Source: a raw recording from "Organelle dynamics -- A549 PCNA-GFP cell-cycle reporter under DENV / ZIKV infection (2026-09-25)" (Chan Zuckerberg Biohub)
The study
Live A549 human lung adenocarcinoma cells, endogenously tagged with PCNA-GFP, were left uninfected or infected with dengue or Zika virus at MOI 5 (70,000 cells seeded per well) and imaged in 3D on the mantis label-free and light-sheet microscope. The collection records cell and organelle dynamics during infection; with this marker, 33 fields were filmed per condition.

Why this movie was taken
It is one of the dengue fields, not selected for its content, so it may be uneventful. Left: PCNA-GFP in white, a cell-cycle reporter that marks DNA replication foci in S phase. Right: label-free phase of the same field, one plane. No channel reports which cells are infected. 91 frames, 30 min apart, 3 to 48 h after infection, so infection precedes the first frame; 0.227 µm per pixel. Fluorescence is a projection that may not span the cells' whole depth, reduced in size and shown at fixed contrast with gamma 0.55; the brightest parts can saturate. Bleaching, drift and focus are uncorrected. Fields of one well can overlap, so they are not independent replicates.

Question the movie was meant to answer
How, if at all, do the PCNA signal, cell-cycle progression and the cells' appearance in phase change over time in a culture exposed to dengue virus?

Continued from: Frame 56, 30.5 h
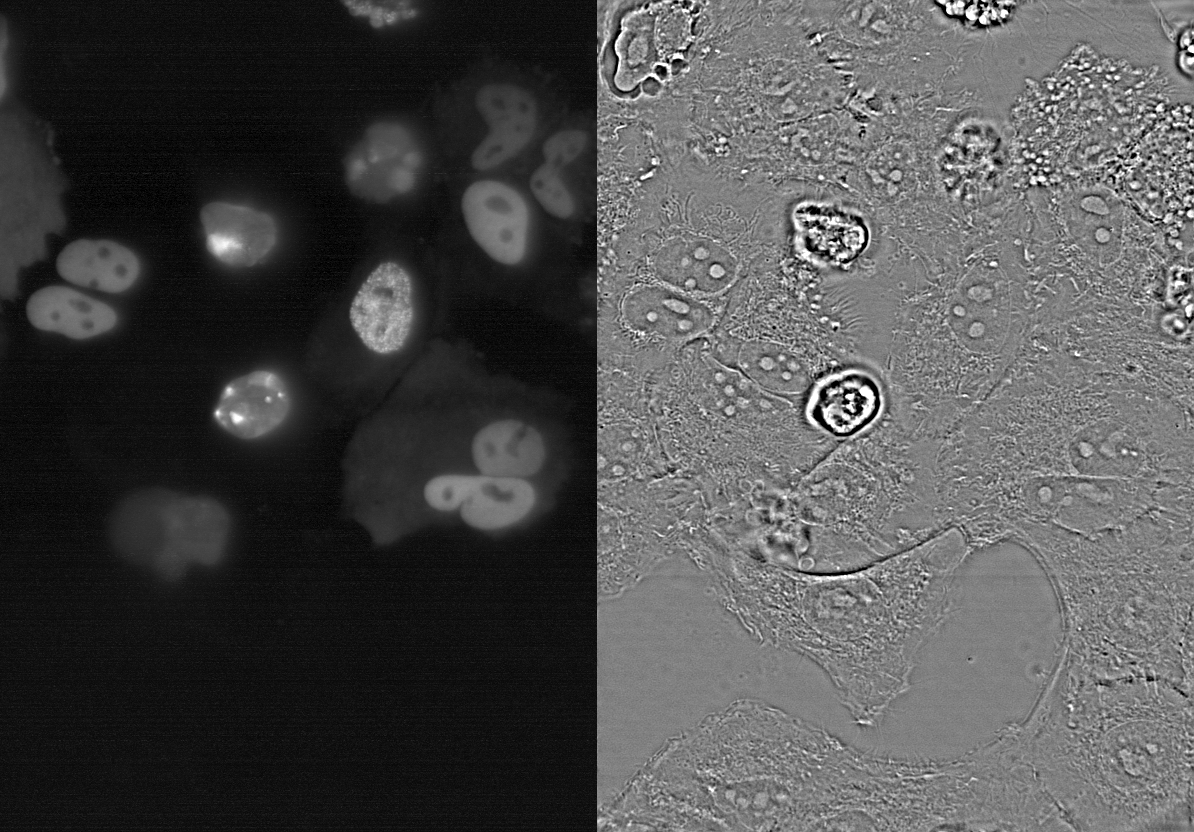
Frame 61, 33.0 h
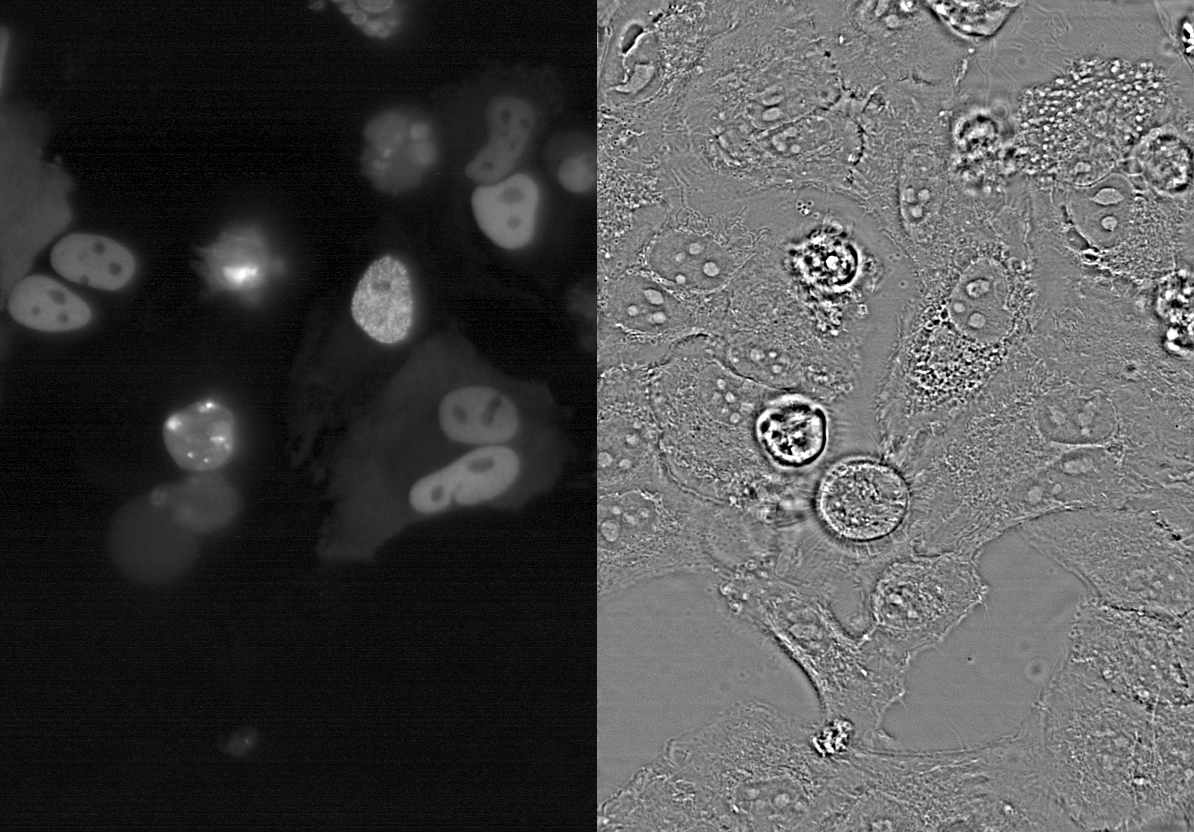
Division of PCNA-dark cells and death of a marked cell now run side by side. The dark cell at the free margin rounds by 31.5 h, is a joined pair at 32.0 h and has spread into two nucleated cells by 33.0 h. A dark cell at the lower right also rounds and appears to split by 31.5 h. Beside the lower corpse, another dark cell becomes a smooth sphere, probably entering mitosis.

One of the right-edge nuclei, still smooth at 31.5 h, shrinks and becomes mottled as its cell contracts at 32.0 h, then ends as a compact round body. This is probably a sixth death, apparently without replication foci beforehand.

The right-of-centre nucleus keeps fine foci 10.5 h after onset, and by 32.5 h its cytoplasm packs dense granules or vesicles beside the nucleus. That could be stress, lipid or membrane remodelling; dengue could cause it but is not shown to. The upper corpse sheds a ragged PCNA-bearing fringe, probably as it breaks up, while separate PCNA-bearing bodies in the upper-margin cell strengthen the fifth death.

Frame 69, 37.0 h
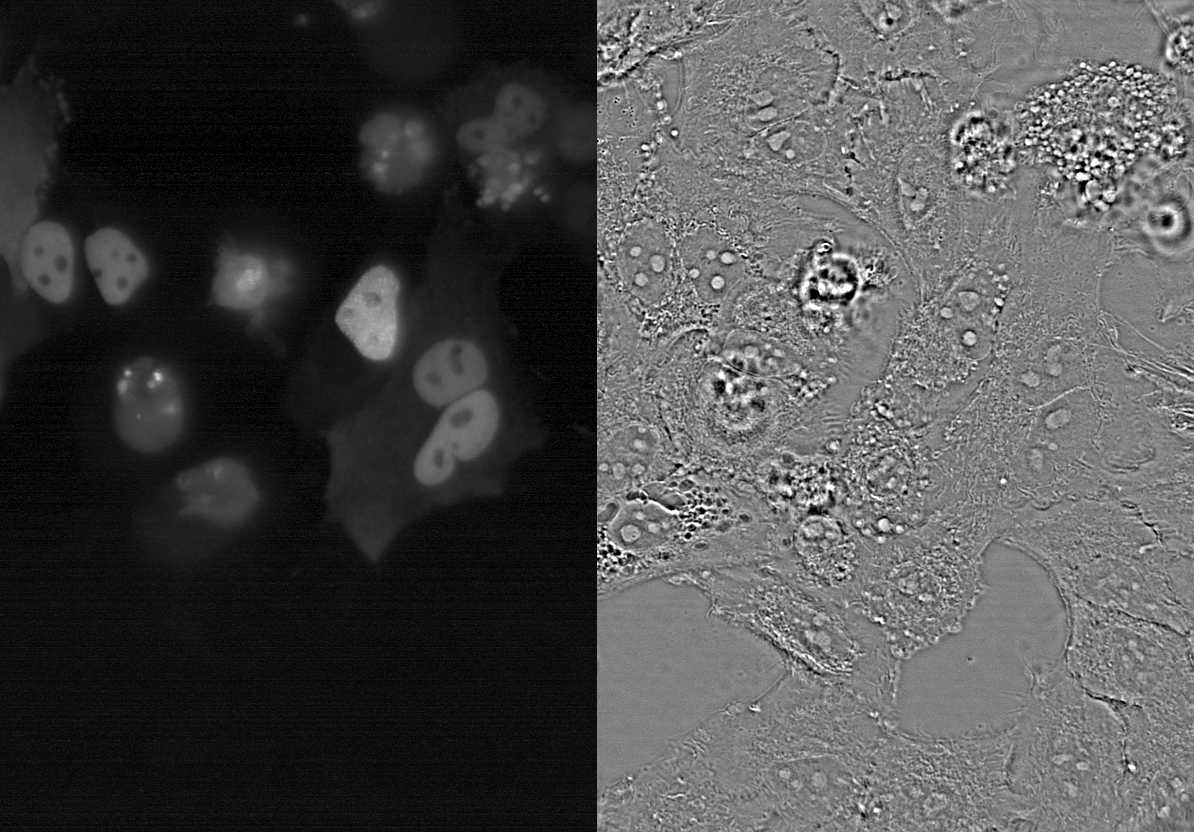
A seventh marked cell dies while a long-replicating cell winds down. Beside the vesicle-rich region near the right edge, a nucleus still smooth and intact at 35.5 h breaks up at 36.0 h and is a cluster of small PCNA-bearing bodies by 36.5 h, as in apoptotic fragmentation; its refractile remains adjoin the vesicles. It is the other daughter of the upper lobed cell and had shown no replication foci in the 24 h since that mitosis, so it probably died from a long G1. The dimmer lobed nucleus above it persists.

Its sister, the right-of-centre nucleus, gradually loses its speckle from about 34 h, leaving only faint mottling at 37.0 h while nucleoli stay distinct. Clamps are probably unloading as S phase ends, about 14 h after onset, but no late-S clumps appeared, so stalled or weakened replication is possible. Its perinuclear granules disperse by 35.0 h, making that change reversible; a PCNA-dark cell at the left accumulates similar ones by 35.5 h.

The dark sphere divides by 33.5 h and respreads, confirming mitosis. The lower corpse abruptly loses refractility and deforms at 37.0 h, perhaps secondary necrosis, yet retains PCNA. Dengue's role remains unresolved.

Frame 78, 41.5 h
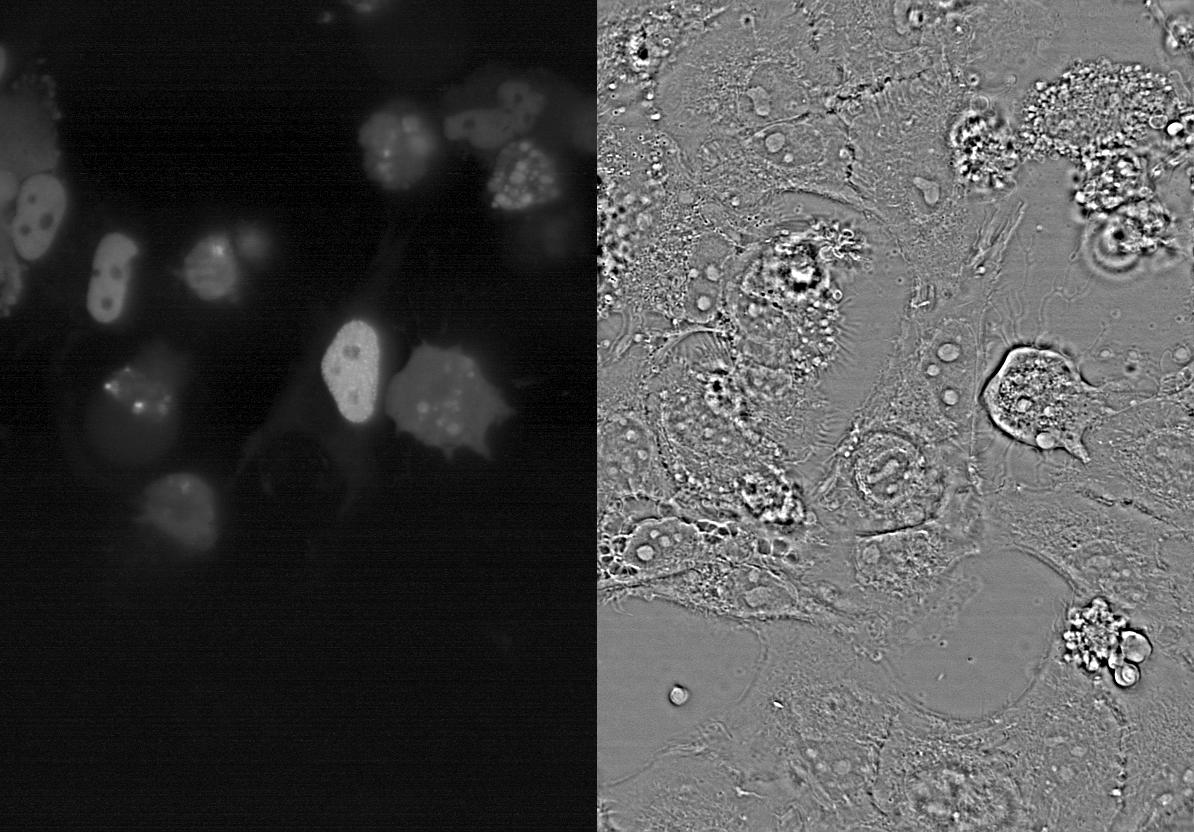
An eighth marked cell dies, this time with two nuclei. The cell holding the round and dumbbell nuclei is smooth and intact at 38.5 h, but by 39.0 h it is a violently blebbing mass. Both nuclei collapse together, so they almost certainly shared one cytoplasm. PCNA crowds into fragments at 40.0 h, then fills an angular cell around small bodies by 41.0 h, probably as the nuclear barrier fails. This favours apoptosis over mitosis, again without visible replication foci beforehand. The retracting cell leaves more bare substrate.

PCNA-dark cells also change. In the upper left corner, the cell vacuolated earlier becomes refractile, granular remains from about 37.5 h, probably dead. Around the lower corpse, another dark cell rounds on retraction fibres at 38.0 h, is constricted at 38.5 h and flat by 39.0 h, probably a division. At the lower right, one becomes a refractile, blebbed cluster by 41.5 h; this may be death, but blebbing mitotic exit is possible. The seventh dead cell's fragments compact into a ball.

The right-of-centre nucleus keeps a faint grain 19 h after S onset, only slightly above that of a smooth nucleus, so a little clamp may remain loaded. Its thin cytoplasm wraps around a dark neighbour, whose round nucleus with large nucleoli excludes PCNA. Marked cells are dwindling while many dark cells survive; dengue's role remains unresolved.

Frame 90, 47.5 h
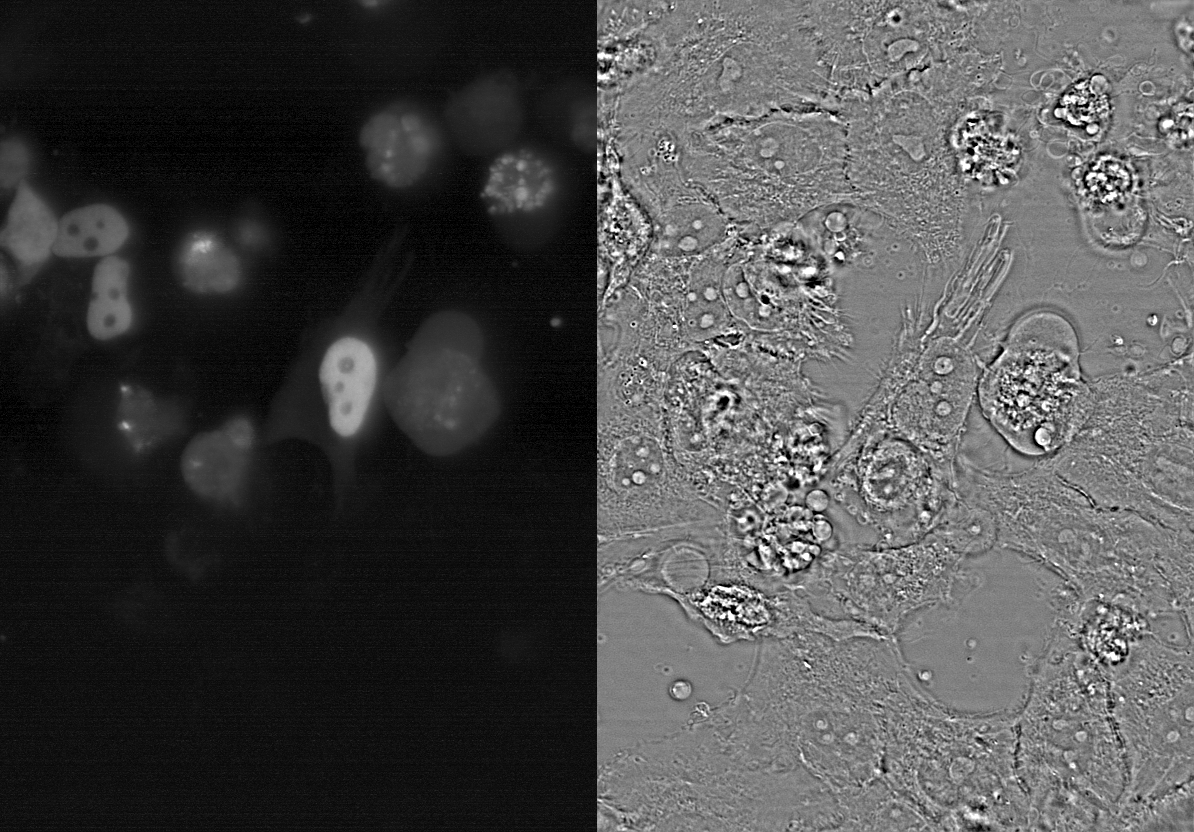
Death now spreads among PCNA-dark cells. The vesicle-laden cell at the left margin and its neighbour contract by 44.5 h and become refractile, blebbed remains, one with a clear balloon. The lower-right cluster never respreads, favouring death over mitotic exit. Near the right edge, the vesicle-rich cell also collapses by 42.5 h; the dim nucleus there breaks into lobes, then its PCNA spreads through a rounded cell, probably a ninth marked death. At the left edge, the flat, PCNA-filled cytoplasm left by the 15 h division, in which no nucleus has come into view, contracts from 44.0 h, becomes granular and shrinks to an angular body, probably a tenth. The two adjoining smooth nuclei survive, so they do not share its fate.

The binucleate corpse inflates a smooth, faintly PCNA-filled blister by 46.5 h, as in secondary necrosis before full rupture. Conversely, the right-of-centre nucleus loses its last faint grain at about 45 h, with nucleoli intact and no visible mitosis. Its dense foci had faded by 37 h, so replication lasted between about 14 and 22 h, depending on whether the residual grain was active forks.

Vesicle accumulation preceding death fits late infection stress, but without an infection marker dengue's contribution remains unresolved.

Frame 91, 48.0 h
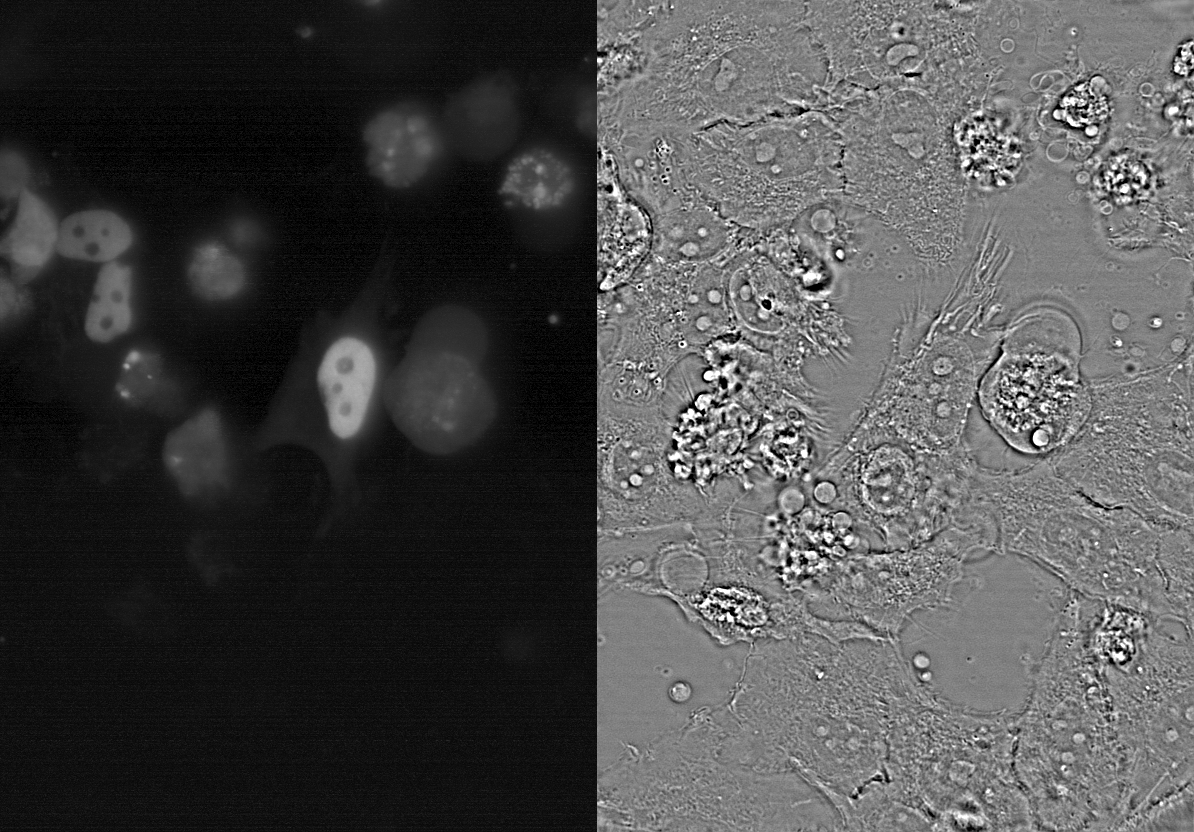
Another PCNA-dark cell probably begins to die as the movie ends. The broad, granular cell beside the central remains pulls into a refractile, lobed heap within 30 min, with almost no PCNA signal. The speed and texture match earlier collapses, but blebbing mitotic exit cannot be excluded without a later frame. At the left edge, the tenth marked corpse gains a smooth, rounded outline, perhaps early swelling. The binucleate corpse's blister still holds faint PCNA, so its contents have not been fully lost.

The right-of-centre nucleus stays bright and smooth with clear nucleoli, consistent with G2 about 3 h after its last faint grain faded, and does not enter mitosis. Two smooth nuclei also persist at the left. No surviving marked nucleus visibly replicates now; the remaining bright foci lie in corpses.

Overall, early cycling gave way to scattered death from about 17 h and more frequent collapse after 40 h, yet many dark cells remain spread. That fits late infection stress, but cannot establish dengue as the cause.

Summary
PCNA clamps gather at replication sites in S phase and disperse when replication ends. During mitosis, PCNA fills the cell, then returns to the daughter nuclei. Early on, these A549 cells cycled asynchronously. About five nuclei were replicating at 3 h; the two lobed ones lost their foci by 9.5 h and divided around 11–11.5 h. Other marked cells apparently entered S phase at 7.5, 8.0, 13.5 and 22.5 h, and divided around 15 and 19 h. PCNA-dark cells divided until about 33.5 h, and probably once more at 38.5 h.

A nearly PCNA-dark cell at the field edge started to die at about 17 h. The first marked death followed at 19 h in a replicating cell, and two more by 20.5 h, one in a cell that had shown no foci. Roughly ten marked cells had probably died by 47.5 h, typically by retracting, blebbing and breaking up their nuclei, as in apoptosis; some corpses later swelled. Deaths of dark cells became frequent after 41.5 h. At 48 h, three smooth marked nuclei persisted, none visibly replicating, while many dark cells remained spread.

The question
The movie answers this partly. Cycling continued early: replication foci are clear at 3 and 14 h, so exposure did not block S phase or mitosis across the culture. After 22.5 h I saw no new marked S entry, but few marked cells remained. Death dominates later: fragmented nuclei and blebbed cells at 21.5 h, scattered corpses at 30.5 h, and many refractile remains in phase at 48 h. Bright late foci lie in corpses and do not indicate replication.

Comparison fields sharpen this. In three uninfected fields, sampled through the same 45 h, marked cells kept entering S phase and dividing (for example at 37, 41.5 and 46 h), and only one clear death was seen, near 45.5 h. Two other dengue fields also gathered corpses from about 23 h. Light damage or the tag alone is therefore an unlikely explanation, and the pattern fits infection. Each condition is one well, however, some dengue fields may overlap, densities differ, and infection of individual cells is unknown.

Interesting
1. Two binucleate-looking pairs arose from divisions seen here: the round and dumbbell pair from the lower lobed cell at 11 h, the left pair from the 15 h division. Each division left a PCNA-filled compartment without a visible nucleus. In the first, it merged with the nucleated part, so cytokinesis probably failed. Neither pair replicated again, for about 25 h until death and about 32 h to the end. An uninfected field also produced a binucleate, lobed cell, but its two nuclei later replicated together and the cell divided again. Binucleation is thus not specific to dengue, while the long block might be. A549 cells have functional p53; p21 staining and DNA content would test a G1 arrest.

2. The right-of-centre cell had dense, fine foci for about 12–14 h, then a faint grain until about 45 h, never clear late-S clumps, and no mitosis. HeLa cells complete S phase in about 7 h, and low-dose hydroxyurea stretches it to 16–20 h with small, diffuse early-like foci [PMC3447815], so replication stress could explain this. The cause is not shown. EdU pulses and γH2AX or phospho-Chk1 staining, compared with uninfected cells, would help.

3. The two upper cells left S phase at about 20.5 and 18 h but died at 25 and 29.5 h without dividing, whereas earlier cells spent about 2–4 h in G2. Cells also died during S phase and from apparent G1, so death is not tied to one phase. Viral antigen with cleaved caspase-3 and cyclin B staining could show whether infection delays G2 before death.

